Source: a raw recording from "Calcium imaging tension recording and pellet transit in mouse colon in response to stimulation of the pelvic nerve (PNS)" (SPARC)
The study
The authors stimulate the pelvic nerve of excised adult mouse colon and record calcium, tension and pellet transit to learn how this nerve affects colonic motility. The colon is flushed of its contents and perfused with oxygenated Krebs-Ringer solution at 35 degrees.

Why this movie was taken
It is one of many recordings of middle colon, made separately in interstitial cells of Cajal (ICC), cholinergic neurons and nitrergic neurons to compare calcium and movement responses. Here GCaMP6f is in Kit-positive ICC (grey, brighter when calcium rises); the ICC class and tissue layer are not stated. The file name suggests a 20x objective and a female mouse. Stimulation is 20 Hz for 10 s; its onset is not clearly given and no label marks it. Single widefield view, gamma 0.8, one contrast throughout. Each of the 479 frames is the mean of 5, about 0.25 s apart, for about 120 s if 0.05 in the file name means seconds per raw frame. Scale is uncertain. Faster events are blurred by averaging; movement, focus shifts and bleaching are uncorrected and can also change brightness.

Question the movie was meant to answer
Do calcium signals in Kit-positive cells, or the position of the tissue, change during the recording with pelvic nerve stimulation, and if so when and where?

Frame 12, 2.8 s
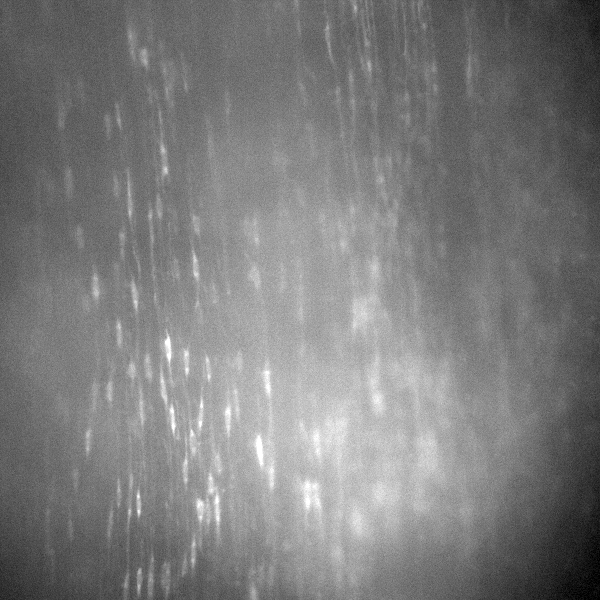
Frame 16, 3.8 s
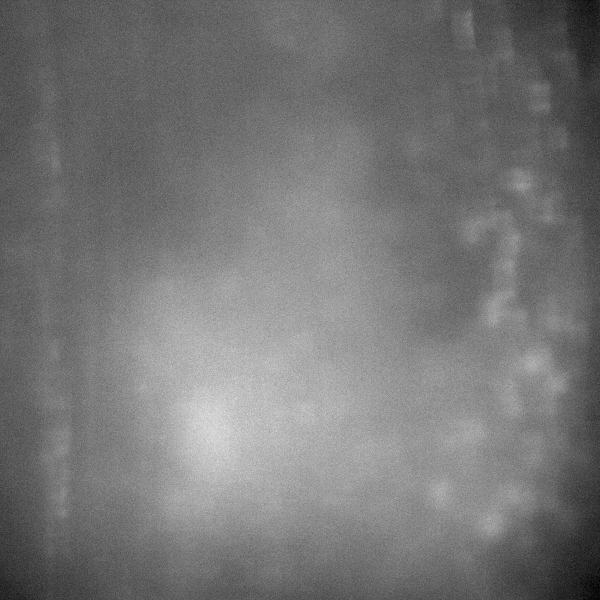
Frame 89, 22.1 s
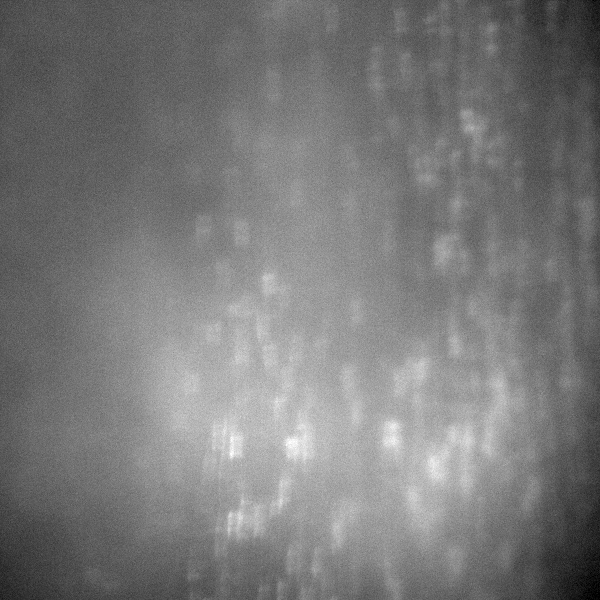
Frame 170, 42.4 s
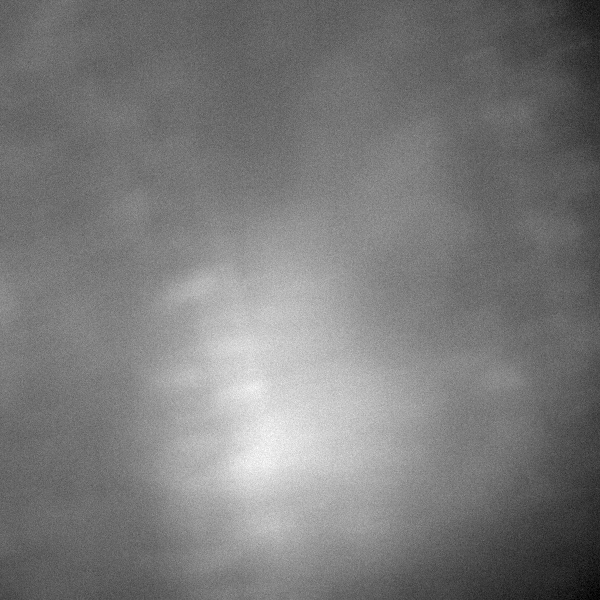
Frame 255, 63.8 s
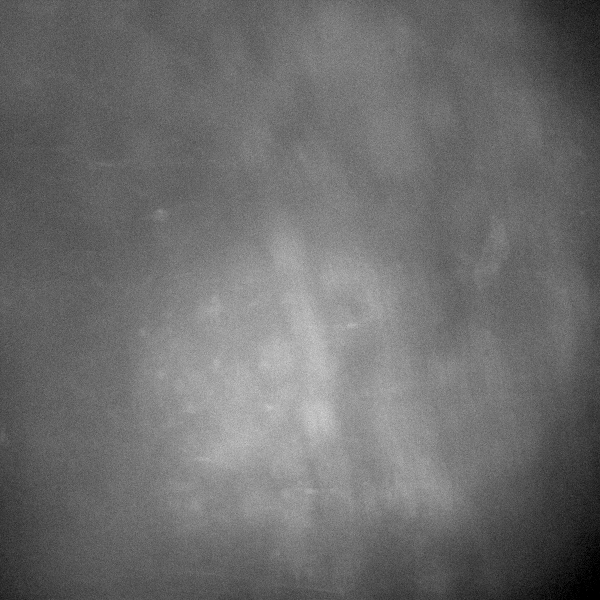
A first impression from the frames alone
A field-wide fluorescence rise begins about 5 s before the largest wall excursion. Frames: brightness climbs from about 30 s, the central tissue saturates at about 34 s and a second peak comes near 39.5 s, while the great sideways slide starts only at about 35.3 s. ICC are very blurred, so refocusing is a poor explanation. Established: in a published protocol for this preparation the pelvic train starts 30 s into the video (PMC11937701). Inference: a summed ICC calcium rise may precede the nerve-evoked contraction. Tissue bunching or lifting toward the objective before it slides could also brighten the field, and the central patch lies where the glow is always strongest.

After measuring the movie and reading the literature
Colon brightens as nerve-evoked movement begins
In three of four recordings of the colon's pacemaker cells, the tissue brightened by about 9 to 21% shortly after the probable time of pelvic nerve stimulation, but this came together with the first movement and compression of the wall, so it cannot yet be read as a calcium signal and does not come before the movement.

What is missing comes first: no calcium-insensitive colour, unstimulated recording, drug control or stimulus mark was available, so the cause of the brightening is untested.

The brightening is real. On ordinary rhythmic activity of about 4 s per cycle, as reported for colonic ICC, mean brightness in the main movie rises from 0.383 to 0.476 at 33.9 s and 0.488 at 39.4 s, beyond all non-overlapping later windows.

The stimulus probably falls at 30 s. The record does not say so, but the likely source paper does, and 4 of 4 Kit movies turn from left to right at 33.1-33.4 s, a coincidence not reached in 20,000 random shifts.

The first reader's order in time does not hold. Brightness drifts up from about 15 s, and its steep rise, 31.4-33.9 s, occurs while the tissue already moves left and is compressed. The large rightward slide follows. Its peak at 39.4 s coincides with the second brightness peak, when most of the field is tissue not there before.

Followed in the same tissue, brightness at 32-36 s rises above every comparison window in 3 of 4 Kit movies: main 1.157, 0519 1.093 and, only just, 0518 1.214. In 0520 it does not (1.034). In the whole field, 0519 and 0518 are less striking and 0520 shows nothing. The nNOS movie does not brighten; the ChAT/CAGGS movie does so later.

Bunching of the wall is a partial account. Brightness follows compression before stimulation in main and 0518, with an estimator that passed a synthetic test. In main compression predicts less than half of the first peak and a fifth of the second; in 0518 it covers the rise until 35 s. In 0519 and 0520 the coupling is absent or reversed, and in main compression seems to persist after brightness has fallen. Focus alone is unlikely, since 0520 blurs similarly. Averaging smears moving cells but cannot raise the mean; saturation clips the peak.

I judge a mixed movement and fluorescence signal most likely, about 55%, and a true early ICC calcium rise possible, about 30%. Nerve-driven ICC calcium responses are known in small intestine; a paper on colonic ICC-MY during motor complexes could not be opened. The nearest opened paper, PMC11937701, describes the same movement but, in the parts read, no ICC rise with pelvic stimulation. A second, calcium-insensitive colour would decide it.

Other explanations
1. Nerve-evoked rise of summed ICC calcium, about 30%. For: same-tissue brightening near 32-36 s in 3 of 4 Kit movies (one marginal), raised trough, residual above compression in main. Against: absent in 0520; 0518 at 33-35 s is covered by compression; cells too blurred to measure; slow climb before 30 s in main; not before the first movement.
2. Ordinary phasic waves at chance height on a drifting baseline, about 8%. For: interval about 4 s and travelling bands throughout; fits 0520. Against: main exceeds every comparison window.
3. Focus alone, about 5%. For: sharpness minimum at the same time. Against: defocus should redistribute, not add, light over a whole field (optics, inference); 0520 blurs similarly without brightening.
4. Lamp, display, averaging or splice artefact, about 2%. Averaging 5 frames smears moving cells (peak speed 173 px/s, about 43 px per frame) but cannot raise mean brightness. One contrast for the whole movie cannot create the time course; saturation clips it slightly. Block peaks are staggered by 1-3 s, and sampled frames are continuous.
Not separated: lifting towards the objective, autofluorescence.

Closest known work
Nearest opened: PMC11937701 (opened in part): same preparation, PNS protocol, movement sequence and phasic ICC calcium; differs in that no ICC or whole-field rise with PNS appears in the passages read. What is left as new is only that early rise in Kit recordings, cause unknown.
PMC7806270 (opened in part): colonic submucosal ICC calcium at about 15 per min in propagating clusters; matches the phasic waves, not the early rise.
PMC5889480 (opened in part): nerve stimulation first suppresses, then raises calcium in small-intestine ICC-DMP; excitatory phase reduced by atropine and NK1 antagonists; other organ, ICC class and stimulus.
PMC4639702 (opened in part): motion tracking and distortion correction for GCaMP in murine colon; neurons and glia.
PMC3008851 (not in the open collection): by title, ICC-MY calcium during mucosal reflexes and the CMMC; may already hold this result, content not checked. Drumm et al 2020 on colonic subserosal and intramuscular ICC: seen only as citations, not found by search.

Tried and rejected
Brightness lead over movement: rejected. Compression as full cause: fails on size in main and on sign in 0520. Whole-field ratio as a same-tissue signal at 39 s: rejected, most tissue is new. First sliding-window chance test: its windows overlapped the event; replaced by non-overlapping windows. Wave lags during the slide: too few tracked bins. My first wording that 0519 merely repeated weakly was changed: weak in the whole field, above all comparison windows in the same tissue. Limits: cumulative tracking may drift, tissue followed by translation only, flat field is a time average, comparison windows are not independent.

